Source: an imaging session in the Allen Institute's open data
# Two old pictures among six new ones: VIP cells of visual cortex switch within a single flash

On the day of this recording, a trained mouse met six pictures it had never seen, mixed with two that it knew from training. One class of inhibitory neuron in its visual cortex, the VIP cell, set them clearly apart. While a new picture was flashing, VIP cells in four visual areas were busy. When an old one took its place their activity halved, although the mouse ran just as fast and its pupil stayed just as wide. Of 77 cells, 76 had a new picture as their favourite, where chance would give about 58.

It is known that VIP cells behave differently on days with new pictures and days with familiar ones. This session shows that the difference need not be a state that lasts the day. It appeared afresh for each picture, in little more than a tenth of a second. Nor did the cells act as one alarm bell. They told the new pictures apart, they differed between areas, and nearly all of them fell quiet when the mouse stopped to drink its reward.

## The circuit and the experiment

VIP cells, named for the vasoactive intestinal peptide they make, mainly inhibit other inhibitory neurons. Their chief targets are somatostatin cells, which restrain the dendrites of excitatory neurons and also inhibit VIP cells in return. When VIP cells win this contest, excitatory neurons are thought to become more responsive and more able to learn. Other work shows that VIP cells receive long-range cortical input and acetylcholine, and that running activates them.

The mouse, a female nearly seven months old, was head-fixed on a running disc. A picture flashed for a quarter of a second every three quarters of a second, with grey in between. After a variable number of repeats the picture changed, and a prompt lick earned water. Occasionally a flash was omitted. The hour-long task was flanked by five minutes of grey screen, and ten showings of a 30-second film ended the session. The mouse ran for 85% of the task.

A two-photon microscope followed a calcium indicator in 31 VIP cells of primary visual cortex (V1) and in three higher areas: 17 lateromedial (LM), 12 anterolateral (AL) and 17 anteromedial (AM). All lay about 170 micrometres deep, except three LM cells at 270. "Activity" below means fluorescence as a percentage above a cell's own quiet baseline. A "rise" is a change in that measure, in percentage points.

## Each picture sets the state of the VIP network

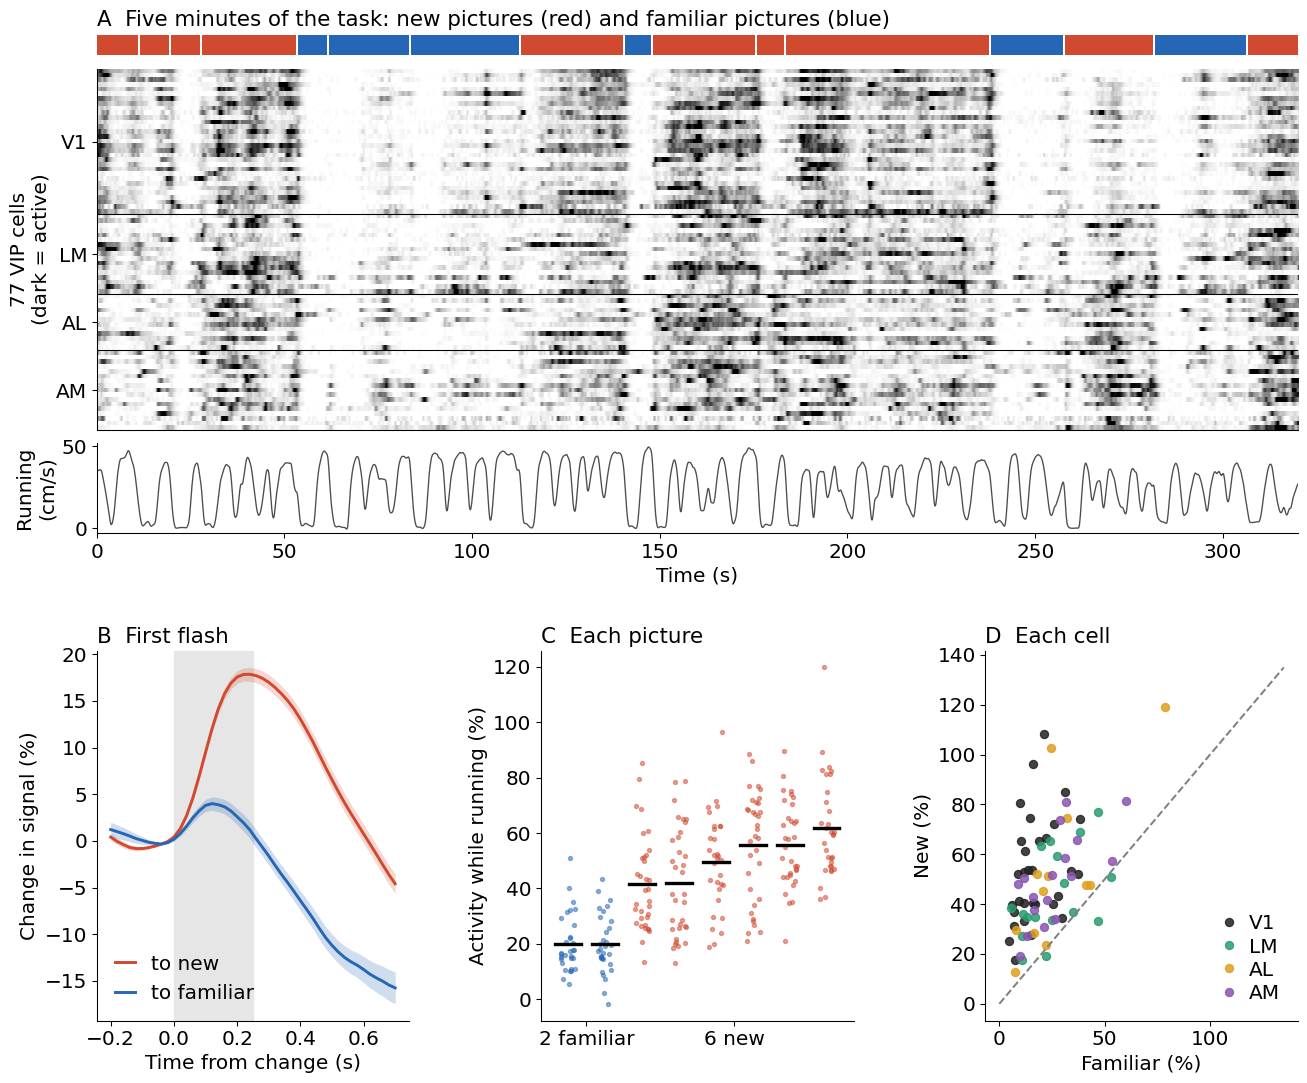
During repeated flashes, with the mouse running and not licking, VIP activity averaged about 50% for new pictures and 23% for familiar ones. On average, each of the six new pictures beat both familiar ones (panel C, one dot per run of repeats). The preference was statistically reliable in 66 of the 77 cells, and only one cell, in LM, reliably preferred the familiar pictures. The contrast was threefold in V1 (54% against 17%) and a little under twofold in the higher areas.

The first flash was enough. A change to a new picture raised activity by 17 points, about twice as much as a repeat. A change to a familiar picture, though it too promised water, gave only a small blip. The fall after it (panel B) largely reflects the fading response to the previous picture, which was usually a new one, and the mouse stopping to drink. In all four areas the two responses parted 0.1 to 0.15 seconds after picture onset, well before the lick at about 0.5 seconds.

The animal's state does not explain the difference. Running speed was 31 cm/s for both kinds of picture, and pupil diameter differed by less than 1%. Allowing for gaze, brain movement, time in the session and time since reward left the gap intact.

Part of the effect may be suppression by the familiar. In the first ten minutes of the task, the cells were 30% dimmer during familiar pictures than they had been while the mouse ran in the last minutes of the opening grey screen, and 71 of 77 shifted that way. New pictures made them 17% brighter than grey. Grey was an unsteady yardstick, however. Activity was already falling during the opening grey screen, and the closing one roughly matched the familiar pictures.

The likely mechanism is a learned, picture-specific tilt in the contest between the two inhibitory classes. Somatostatin cells in V1 respond more to a grating once it is familiar (Hayden and colleagues, 2021), although that effect took seconds to develop. If familiar pictures recruit them quickly here, they could cut the VIP response short. Weakened excitation would be an alternative, and neither was recorded. There is also a duller possibility. VIP cells are sensitive to contrast (Millman and colleagues, 2020), and the two familiar pictures might simply be poor stimuli. A given pair would rank lowest of eight by luck one time in 28. The match to earlier day-by-day comparisons (Garrett and colleagues, 2020) makes familiarity the better reading.

## The cells also say which new picture it is

VIP cells are usually described as broadly tuned (Mesik and colleagues, 2015). Here 73 of 77 distinguished among the six new pictures. On trials not used to choose its favourite, the typical cell was 1.7 times as active for that picture as for the other five, and about 20 cells were more than twice as active.

A few were real specialists. One V1 cell reached 145% for one new picture, 36 to 65% for the other five, and about 10% for the familiar pair. One AM cell reached 207% for a different picture and no more than 70% for any other. Neighbours tended to agree: 19 of the 31 V1 cells shared a favourite, which only 3 of the 17 AM cells chose.

Once a new picture had been repeating, the pattern across cells identified it 92% of the time in held-out runs, where chance is 17%. Running, eye and brain movements alone gave 18%. The slow calcium signal carries over from earlier repeats, so this is not the work of one flash. The rise evoked by the first flash alone identified the picture about 65% of the time. Patterns from the first half hour identified pictures in the second only 51% of the time, so either the code or the optical view of it shifted. And the familiar pictures were not erased: the cells told those two apart 83% of the time, against at least 96% for any pair of new ones.

VIP cells probably inherit these preferences from nearby excitatory neurons that view the same part of the scene. If so, a new picture would lift inhibition most in the patches of cortex that it drives.

## A missing flash releases V1 and AL, but not AM

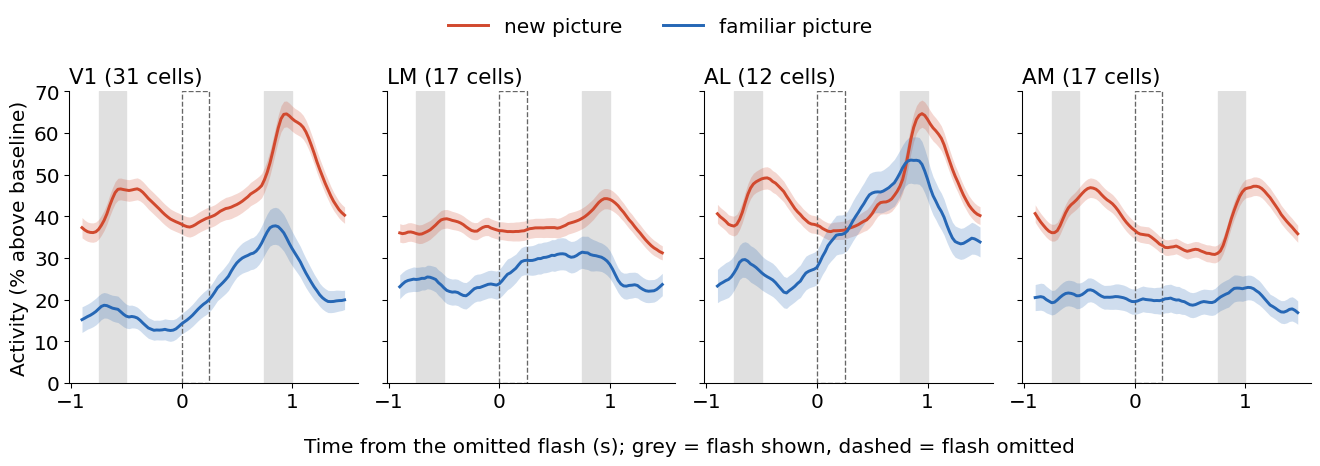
VIP cells are known to ramp up when an expected familiar picture fails to appear (Garrett and colleagues, 2020). That ramp survived here, on a day dominated by new pictures, but not in every area. Across 43 omissions of a familiar picture, activity climbed by 19 points in V1, 7 in LM and about 22 in AL, where two cells supplied much of the rise. In AM it changed by minus 1. The climb was reliable in 19 of 31 V1 cells, 3 of 17 in LM, 4 of 12 in AL and 1 of 17 in AM. The AM cells were not unresponsive, since 15 of them preferred new pictures. The novelty response and the omission ramp can therefore come apart.

When a new picture was omitted, V1 climbed by only 7 points and AM fell by 8. The smaller V1 climb is partly a matter of starting higher, because firing inferred from the calcium signal was about the same in both kinds of gap.

The ramp need not signal surprise. With familiar pictures, cells in V1, LM and AL were already climbing by 3 to 5 points in the last quarter second of an ordinary grey interval. The next flash cut the climb short, and an omission let it continue. AM lacked this small climb too. Electrical recordings in the same task likewise show ramps that run straight through the time of the missing picture (Nitzan and Buzsáki, 2025). A plausible mechanism is recovery from the inhibition left by each flash, pushed along by a steady background drive. No cell ramped reliably in the 16 omissions during which the mouse stood still. But it was licking in all 16, and 14 fell just after a reward, so they do not show that running supplies that drive.

## Drinking quiets the network, apart from a cell that likes stopping

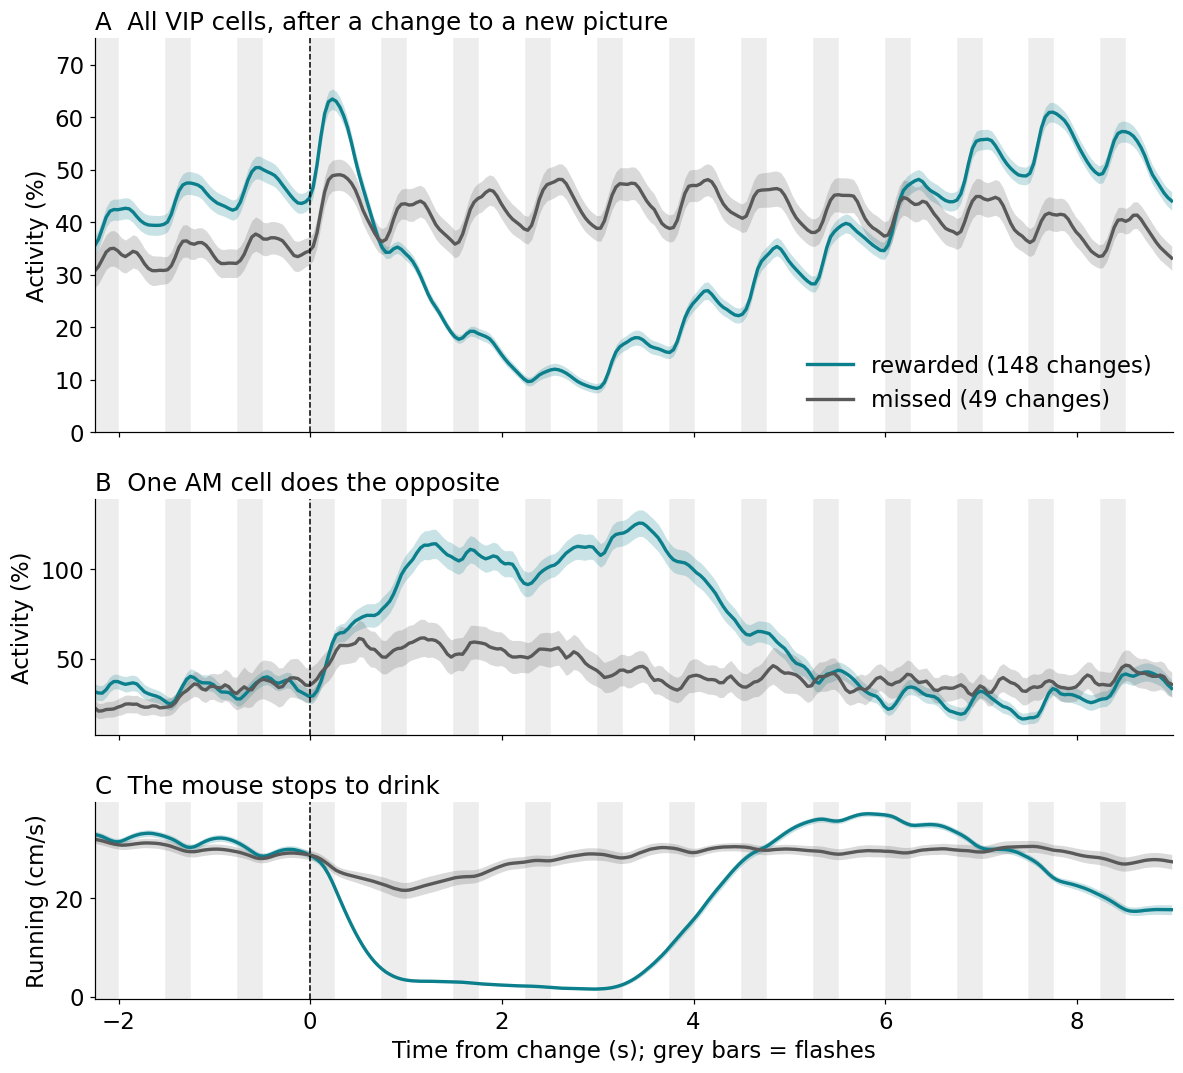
Early in the learning of an auditory task, reward excites most VIP cells across the cortex (Szadai and colleagues, 2022). In this practised mouse the opposite followed. After a rewarded change to a new picture, activity fell from 46% to 13% within about three seconds, although that picture was still flashing. The fall was reliable in 71 cells, and only two rose. After missed changes there was no fall. The cells were thus least active during the first few repeats of a picture that the mouse had just reported.

The mouse stopped running to drink, and this is probably much of the cause. During its one long rest, in front of the closing grey screen, its pupil narrowed by 15% and the population also sank to baseline, with 72 cells less active than when running resumed. Speed itself mattered little: from a slow 8 cm/s to over 40, activity during new pictures stayed between 52 and 58%.

Stopping may not be the whole story. Stops without licking lowered activity only from 38% to 34%, although they typically lasted half a second, against nearly three seconds for a drink. After a reward, running was back to normal 4.8 seconds after the change, while the cells needed about 6.5 seconds. The pupil also narrowed by 4% during drinking. A reasonable guess is that settling down to drink withdraws a shared arousing input, such as acetylcholine, without which even new pictures drive VIP cells poorly. Reward and prolonged stillness cannot be separated here.

One AM cell did the reverse of its neighbours, climbing from about 35% to 120% during drinking. It looked like a reward cell, but it also rose in 33 of 39 stops with no licking at all. During the long rest it averaged 83%, against 33% during running. It is better described as a stopping cell, and it shows that the VIP label covers cells with opposite relations to movement.

## Novelty wears off slowly and unevenly

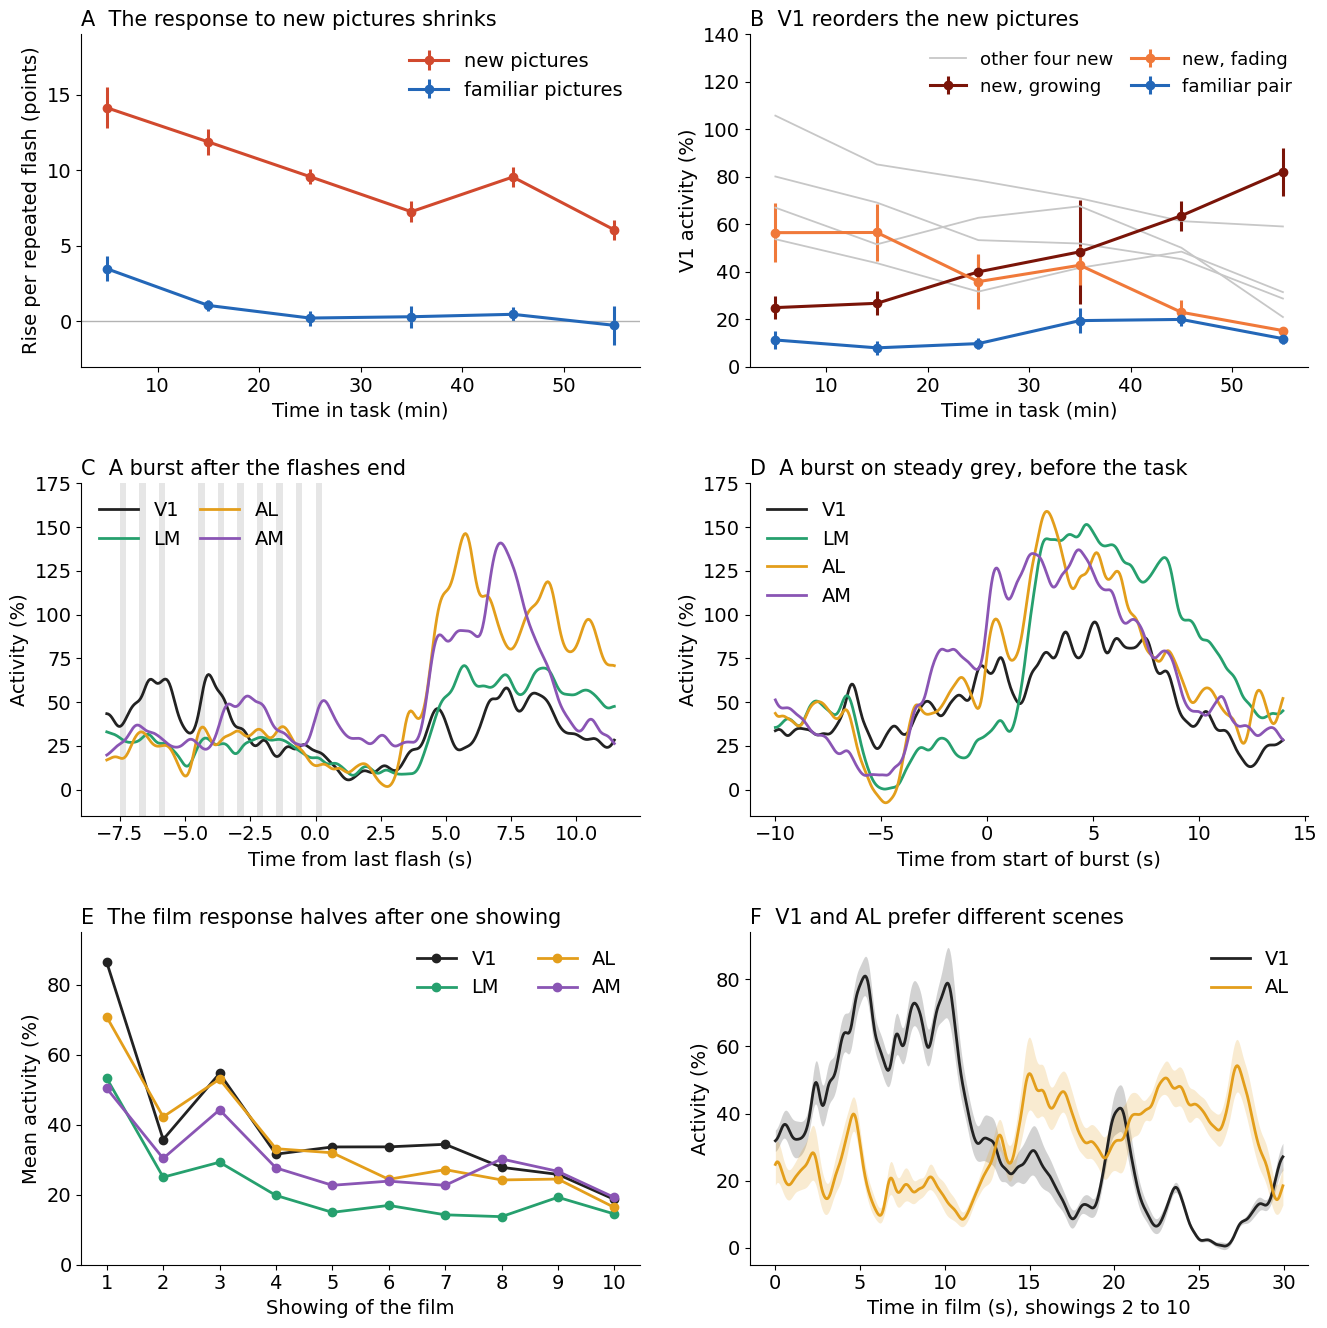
Averaged over all trials, the drinking pause would look like strong adaptation to the repeated picture. The 49 missed changes to new pictures, over half of them after the mouse had stopped working, show repetition without drinking. The first flash evoked a rise of 14 points and the second about 7. The response then stayed between 6 and 8 points through the ninth flash, and overall activity did not decline. Adaptation over seconds was a single step, of the kind that depressing input synapses could produce.

Over the hour, each new picture flashed 540 to 721 times. The rise per repeated flash shrank from 14 points in the first ten minutes to 6 in the last ten (panel A), with a clear downward trend for five of the six pictures. As a group they stayed above the familiar pair, which by then evoked nothing. In the last ten minutes a change to a new picture still gave about 14 points, and a change to a familiar one minus 2. For most pictures, becoming familiar to these cells takes more than this hour, and perhaps needs days or sleep.

The average hides a reordering in V1 (panel B). Activity during one new picture sank from 56% to 15%, close to the familiar level. For another it climbed from 25% to 82%, from last place among the new pictures to first, and 28 of the 31 cells moved that way. The higher areas showed no such climb. Simple fatigue or fading of the indicator cannot reorder pictures. Changing local synapses could, but so might the slow shift of gaze that occurred over the hour.

The familiar pictures had a short history of their own. They evoked 4 points per flash in the first ten minutes and essentially none afterwards. The arrival of a new picture set may briefly raise the gain for everything. For the same reason, not all of the decline need be learning. The mouse stopped working during the last ten minutes and the imaged tissue drifted, although the decline was similar in the 36 cells with the steadiest brightness.

## Bursts in the higher areas, and a film that pulls areas apart

When the flashes ended for good, the cells stayed quiet for three to four seconds and then burst (panel C). Compared with the last minute of the task, activity went from 26% to 101% in AL, from 44% to 100% in AM and from 22% to 55% in LM, but only from 27% to 39% in V1. Running and pupil held steady, and the mouse did not slow until about 12 seconds after the last flash. This happened once, and the end of the flashes need not be the cause. A larger burst came half a minute before the task, with nothing changing on the screen, and reached about 125% in the higher areas and 75% in V1 (panel D). Both may reflect a non-visual input that favours the higher areas, but the trigger is unknown.

The start of the film drove the V1 cells to their highest sustained activity of the session, relative to baseline. Across all areas, activity averaged 67% in the first showing, 33% in the second and 18% in the tenth, with a partial rebound in the third (panel E). Seventy-two cells fell between the first two showings, while running speed rose slightly. The mouse had probably seen this film on earlier days, so the quick fading may reflect passing surprise at its onset more than new learning.

Most cells, 72 of 77, followed the film reliably, but areas followed different parts of it (panel F). V1 cells averaged 63% during an early stretch and 15% during a late one. AL cells did the reverse, at 21% and 43%. Their average time courses had a correlation of minus 0.68, and the sign was negative in all ten showings. One brain-wide arousal signal cannot produce that. Local visual input can, whether because the areas prefer different features or because the two patches viewed different parts of the screen.

## The mouse shares the bias, but VIP activity is not its decision

The mouse worked for 54 minutes and then stopped responding. Until then it caught 87% of changes to new pictures (144 of 165) and only 49% of changes to familiar ones (27 of 55). It also licked wrongly at 13% of repeated new flashes, against 5% of familiar ones. It behaved as though newness were itself evidence of a change.

It is tempting to think that VIP cells cause this by amplifying the cortical response to new pictures. The trial-by-trial evidence is weak. The cells rose by 17 points for new pictures that were caught and 14 for those missed, a marginal difference, and they still rose by 14 after the mouse had quit. Familiar changes that were caught evoked only about 1 point. Five new pictures were caught at least 86% of the time. The sixth also drove the cells well, yet was caught no more often than one of the familiar pair, 16 times in 28. A population-wide VIP burst was neither needed for a lick nor enough to produce one.

These results come from one mouse, with one small patch of each area. They suggest that VIP cells combine a slow permission signal, present while the animal is on the move, with a fast and local visual drive that long experience turns down picture by picture. That this opens the cortex to learning about unfamiliar things is a reasonable guess, which would need recordings from the cells they inhibit.

